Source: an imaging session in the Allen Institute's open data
# Running reveals a shared image preference in VIP cells of mouse visual cortex

VIP cells are inhibitory neurons best known for signalling that an animal is aroused and moving. In this mouse, four of them in primary visual cortex also depended strongly on what she saw. While she ran, they all favoured the same two of eight long-familiar pictures, and their activity did not fade as either picture repeated. One cell typically waited more than three seconds before it burst. When she stood still, the preference all but disappeared.

Two other cells followed another rule. They were nearly silent, but sometimes produced a very large burst when a picture failed to appear, almost always while the mouse was still. These are observations on seven cells in one session. They show what a cell class can contain, and cannot say how common each pattern is.

## The circuit and the experiment

The cells express vasoactive intestinal peptide (VIP). Other work has established that VIP cells inhibit somatostatin interneurons, which inhibit pyramidal cells, so VIP activity tends to release the cortex from inhibition. Somatostatin cells inhibit VIP cells in return. Running favours the VIP side of this contest, while large high-contrast patterns favour the somatostatin side (Millman et al., 2020, eLife). In trained mice, familiar images suppress VIP cells, whose activity climbs between images and climbs further if one is left out (Garrett et al., 2020, eLife).

The seven cells, called A to G here, lay 175 micrometres deep, in layer 2/3 of a six-month-old female. They carried the calcium indicator GCaMP6f and were imaged 31 times a second. The mouse had learned to report image changes for water and had seen this image set in 43 earlier sessions. This was her first passive session with it, without rewards, and she was free to run on a disc.

For an hour, an image flashed for a quarter of a second, followed by half a second of grey. Each image typically repeated twelve times before another replaced it. There were 357 changes and 175 omitted flashes. Five minutes of steady grey came before and after, and a short film ended the session. Faint screen light reaching the microscope confirmed the flash times to about one frame.

Activity is given as the percentage by which a cell's fluorescence exceeded its resting level, after removal of the surrounding background. A burst means an abrupt calcium rise far above the noise; individual spikes were not resolved.

## Running lifts five cells and leaves two behind

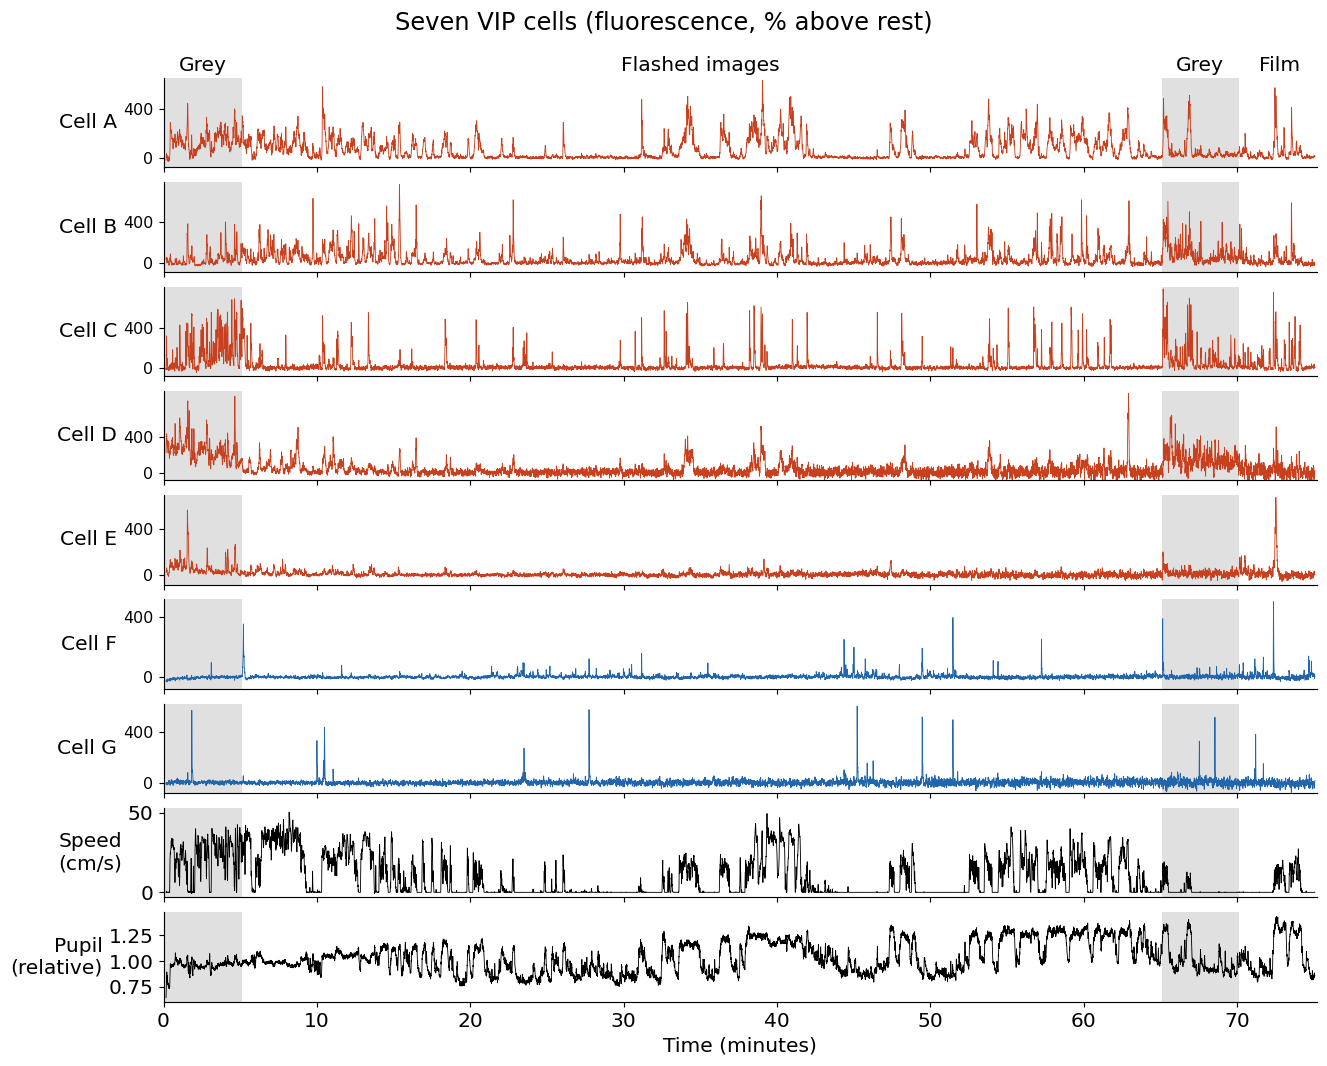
The figure shows the whole session, with cells lifted by running in red and the other two in blue. The mouse ran for 42% of the image hour, averaging 22 cm/s, and stood still for 52%. Her pupil was about a quarter wider when she ran.

Cell A followed this state most closely, averaging 142% above rest during running and 6% during stillness. Cells B, C and D reached 84%, 34% and 61% during running, and E a modest 14%. Cells F and G moved slightly the other way, by 9 and 5 percentage points, in G's case almost wholly through its responses to omitted flashes. Cell F burst four times as often in stillness as in running.

The rise was slow. Across 34 starts from rest, speed reached half its peak in about 0.5 seconds and the pupil in 0.9 seconds, whereas cells A and B took 2.3 and 2.8 seconds. The indicator adds some delay, but the cells seem to track a gathering state more than the first steps. Acetylcholine, released during running and known to excite VIP cells, is a likely source. Running and pupil size were too entangled here to credit either alone.

Exceptions like F and G have a precedent. Among molecularly identified interneurons in visual cortex, most VIP cells preferred running, but one type, marked by the gene Reln, preferred rest (Bugeon et al., 2022, Nature). That type is thought to lie in layer 1, above these cells, and whether F and G belong to it is unknown.

## Four cells favour the same two images

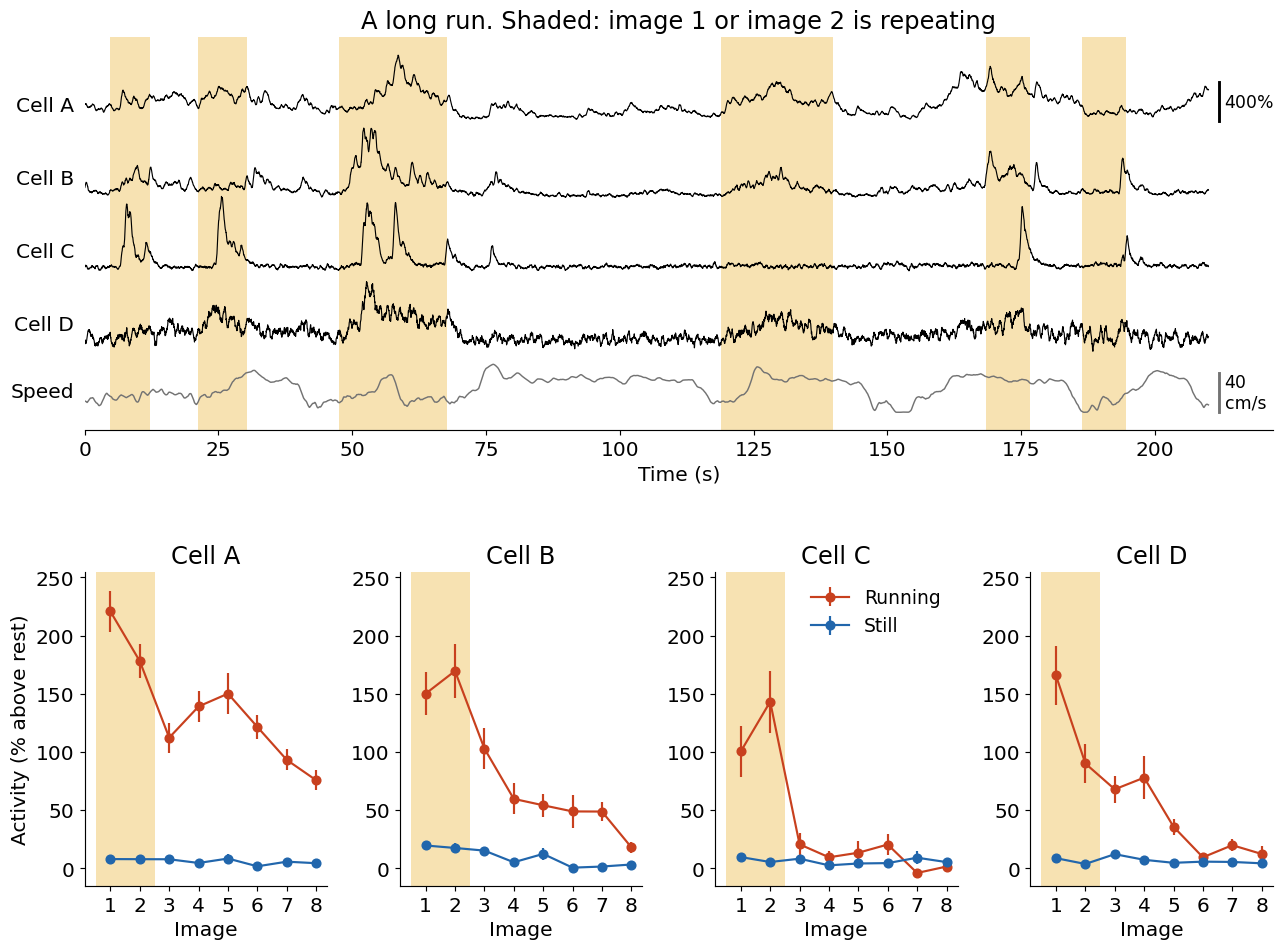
Running alone did not set the level of activity. Within one long run with brief pauses, shown at the top, cells A to D swelled and subsided as the pictures changed. The lower panels give their mean activity, with standard errors, from the fourth flash of each image onward. Images are numbered by their overall effect.

All four cells put the same two images first; cell E did not share their preference. During running, cell A averaged 200% with those two and 114% with the other six. The corresponding values were 160% and 53% for B, 121% and 10% for C, and 129% and 35% for D. The four cells' profiles across the eight images correlated at 0.71 to 0.93. Image identity accounted for 36 to 41% of each cell's variation across 169 sequences of repeats, where chance would give 4%. For the four cells together, the two images that led in the earlier half of these sequences led again in the later half.

Stillness nearly erased the pattern. Only cell B kept a detectable preference, at about 19% against 7%. The seven cells together identified the image in 36% of held-out running sequences, but in only 14% of still ones, close to the chance level of 12.5%. Sparse firing during stillness could have escaped the indicator.

The favoured pictures did not simply excite the mouse. She ran at 20 cm/s during them and 21 cm/s during the rest, and neither speed nor pupil size depended reliably on the image. Allowing for speed, pupil, gaze, brain movement and elapsed time left the preference intact. It was just as strong in the grey gaps, so stray light from the pictures cannot explain it. The surrounding tissue, which contains VIP processes, showed the same preference, but at about a twentieth of the size seen in cells A to C and under a quarter of that in the dim cell D.

A plausible explanation is that these cells share an input that pools activity over the local patch of cortex, and that running brings them close enough to threshold for this input to matter. If so, the disinhibition that accompanies running depends strongly on what the animal is looking at.

## The preference takes several flashes to develop

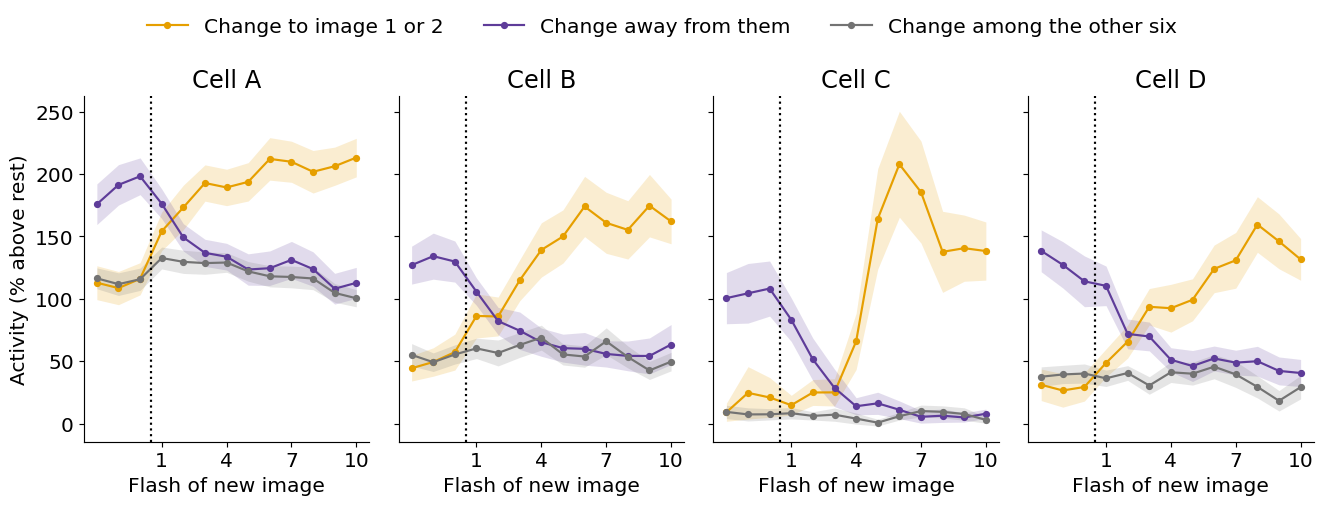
The figure follows the four cells through image changes made during running. After 30 changes from one of the other six images to a favoured one, their combined activity was higher on flashes five to eight than on flashes one and two in 27 cases. Cell B rose from 85% to 163%, cell D from 56% to 125%, and cell C from 20% to 165%. The rise ended by the sixth to eighth flash, and cell C then fell back somewhat. Speed and pupil stayed level meanwhile. After 29 changes in the opposite direction, most of the excess was gone within three flashes.

Calcium signals accumulate, and that alone could explain the quick, smooth rise of cell A and part of the rise in B and D. It cannot explain cell C, whose activity came in distinct bursts. This cell burst on only 2 of 109 flash cycles among the first three of a favoured image, and on 45 of 361 later cycles. It burst within the first ten flashes after 20 of the 30 changes, with a median wait of 3.6 seconds.

Change itself meant little to these cells. Averaged over all changes in either state, no cell rose by more than 9 percentage points on the changed flash. The 64 changes among the six less effective images produced no build-up.

Slowly growing VIP responses have been seen with ten-second gratings, during which most somatostatin cells weaken (Heintz et al., 2022, Nature Communications). A similar process could act here, across separate flashes and despite weeks of familiarity. As a guess, each repeat wears down the inhibition that the image recruits. With two of the images the VIP cells eventually escape, and then suppress their own inhibitors. That feedback would explain why cell C switches on late and abruptly.

## The favoured images may be those that suppress least

Three of the cells, at least, were not answering the flash in the ordinary way. During running, the fluorescence of A, B and C climbed through the late part of the grey gap, peaked 30 to 65 milliseconds after the next image appeared, and then fell. Of 59 bursts that cell C made during running and regular flashing, 43 came in the last quarter second of the gap, which is only a third of the cycle.

With the mouse still, an empty screen suited the cells better than the image stream. Cell D averaged 6% during the last twenty minutes of images and 171% on the grey screen that followed, a rough figure because the cell was by then very dim. Cell B went from 12% to 73%, C from 8% to 52%, and A from 4% to 27%. The pupil was the same size in both periods. So these cells can be active without running, provided the pictures stop. Suppression was less general at the start of the session, when the mouse was running. As the flashes began, the fluorescence of C and D fell by 40 to 50%, but A and B changed little.

Cell C gives the clearest comparison. During running it burst 9.5 times a minute on the opening grey screen, 0.7 times a minute with the six less effective images, and 10 times a minute on later repeats of the favoured two. Its best images merely returned it to about its blank-screen rate.

The simplest reading is that each flash recruits inhibition, probably from somatostatin cells, and that the favoured images recruit the least. Excitation following the disappearance of those images remains possible, especially for A and B, and cell A did rise from their very first flash. The pictures were not available for inspection, so the feature that sets the two apart is unknown. Local brightness is one candidate: images that cast less stray light into the microscope tended to give more activity, with a correlation of −0.7 across only eight images.

## Behavioural state shifts which cells answer an omission

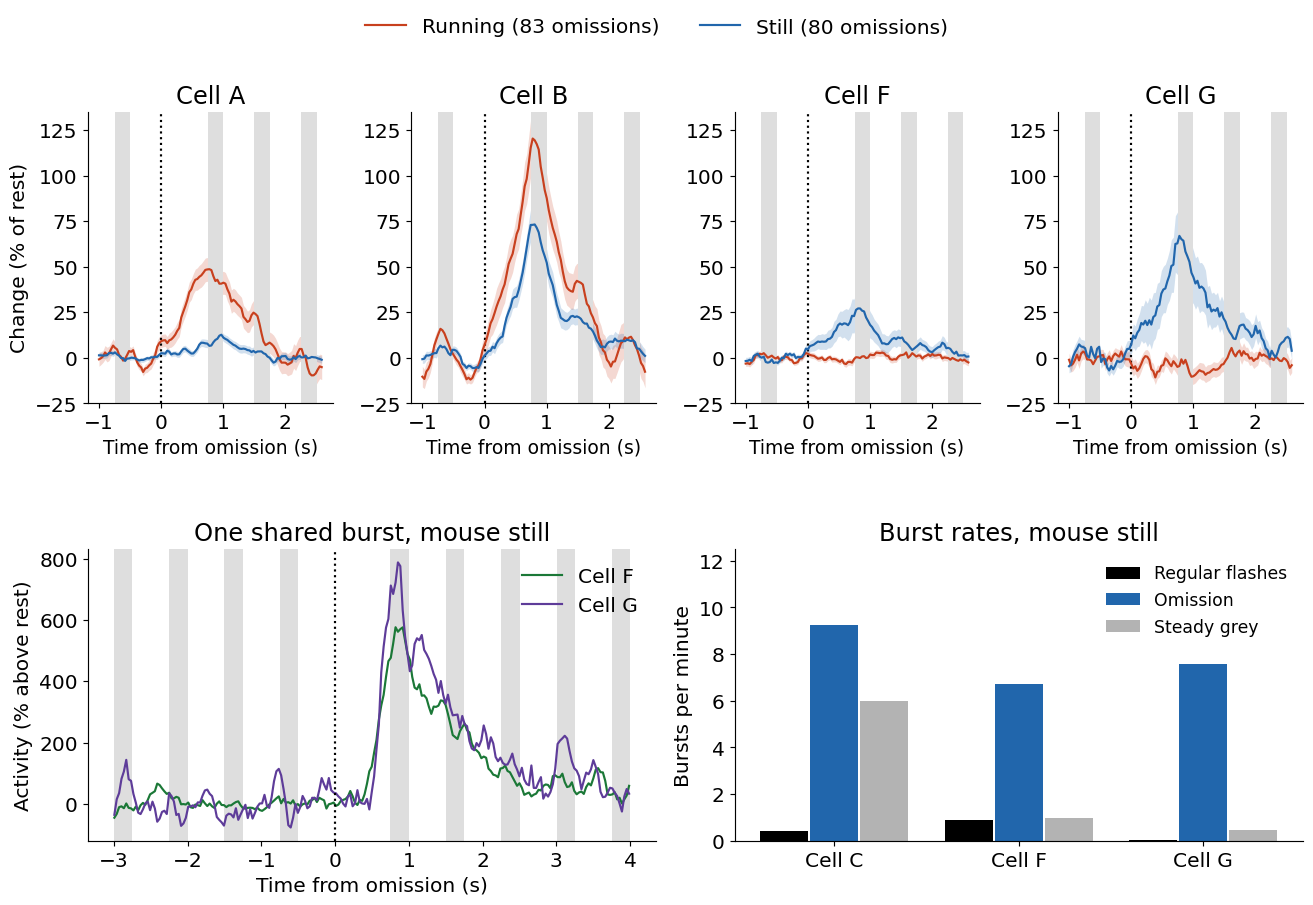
An omission stretches the grey gap from 0.5 to 1.25 seconds. As expected from earlier work, all seven cells rose on average, by 8 to 77 percentage points, and peaked around the time the next image arrived. Cell B was the most dependable: on 55% of omissions it rose more than it did on 95% of ordinary cycles. In the figure, grey bars mark images and the dotted line marks the missing one.

The omissions fell almost evenly between the two states, 83 during running and 80 during stillness, and they recruited partly different cells. Cell A rose by 40 points during running and only 5 during stillness. Cell B responded in both, by 93 and 57 points, as did C, by 30 and 52. For C, D and E the two states did not differ reliably. Cells F and G rose by 18 and 46 points during stillness and not at all during running. At least one of this pair burst on 13 of the 80 still omissions and on none of the 83 running ones. Such bursts occurred in both halves of the hour, though F's average response came almost entirely from the second.

Movement does not explain them. On all 13 occasions the mouse stayed still, no rapid eye movement was detected, and the brain barely shifted.

The omission signal therefore did not just grow with arousal. Part of it passed from one set of cells to another. One possible cause is that the same neuromodulator excites some VIP cells and inhibits others through different receptors. Another is that the running cells inhibit the quiet pair. The recording cannot distinguish these.

## Two quiet cells turn rare bursts into an apparent ramp

The average response of cell G looks like a smooth ramp, but its large responses were sudden events. The cell burst just 18 times in 75 minutes, with a median peak about 550% above rest. Isolated bursts in F and G rose in 0.2 to 0.3 seconds and fell by half in under half a second. Cell G's omission bursts came anywhere from 0.03 to 0.72 seconds after the missing flash was due. Averaging these scattered events produces most of the ramp.

They were rare but informative. Of G's ten bursts during still viewing of the images, nine fell within omissions, which occupied only 4% of that time. The two cells also tended to burst together, although their cell bodies were well separated. Between a quarter and a third of G's bursts came within 0.07 seconds of one in F. Both burst on four of the same still omissions, where independent cells would have done so about once. A shared input or electrical coupling could account for this.

Is an omission anything more than a short stretch of grey? With the mouse still, cells F and G burst 6.7 and 7.6 times a minute during omissions, but only 1.0 and 0.5 times on steady grey. The counts are small, yet the contrast also held for omissions late in the session, close in time to the grey screen. Cell C burst at more similar rates, 9.3 and 6.0 times a minute, but its largest bursts were about five times as frequent during omissions.

The preceding images thus seem to promote these bursts, beyond the effect of grey alone. This need not imply prediction. A rebound from repeated inhibition would do the same, and spike recordings in this task show visual cortical firing ramping straight through the moment of omission without a distinct response (Nitzan and Buzsáki, 2025, Science Advances). In keeping with a rebound, all 26 of F's other bursts during still viewing fell late in ordinary grey gaps.

Neither F nor G was confined to stillness. Cell G burst three times during running in the image hour. Cell F was strongly active for several seconds when the flashes first began, with the mouse running, and its two largest bursts came as she was setting off. One of these came just as the flashes ended, within a tenth of a second of when the next was due, so F may be able to answer a missing image at the start of a run.

## The pupil widens over the hour, but omissions do not rouse the mouse

Between the first and last ten minutes of images, the pupil during running widened by 23% while running speed fell from 27 to 19 cm/s. The cells shared no corresponding trend: A's running activity rose from 117% to 151%, while B's fell from 95% to 70%, each in the direction of its drifting brightness. Cell B's omission response did not wear out, averaging 64, 69 and 94 points in successive thirds of the hour.

The mouse herself gave no sign of surprise. Her pupil changed by 0.1 ± 0.2% after omissions and by −0.2 ± 0.2% after image changes, and omissions did not alter her speed. Rapid eye movements were followed by small rises in cells A, B and C, of 6 to 15 points, but omissions without them evoked full responses. The omission signal is therefore unlikely to be a by-product of movement or a surge of arousal. It could arise within the visual circuit or arrive from elsewhere.

## How far this goes

The focal plane probably drifted. Five cells lost 59 to 79% of their resting brightness over the hour, while A and C brightened. Slow trends are therefore uncertain, and small late events in the dim cells may have been missed. Drift cannot readily explain the image preference, which was shared by two brightening and two fading cells and switched within seconds.

Somatostatin and pyramidal cells were not recorded, so every mechanism above is an inference. What the session does show is that neighbouring VIP cells need not carry a single arousal signal. Here their activity depended jointly on whether the mouse was running, which picture she saw and, most clearly in one cell, how many times it had just repeated.

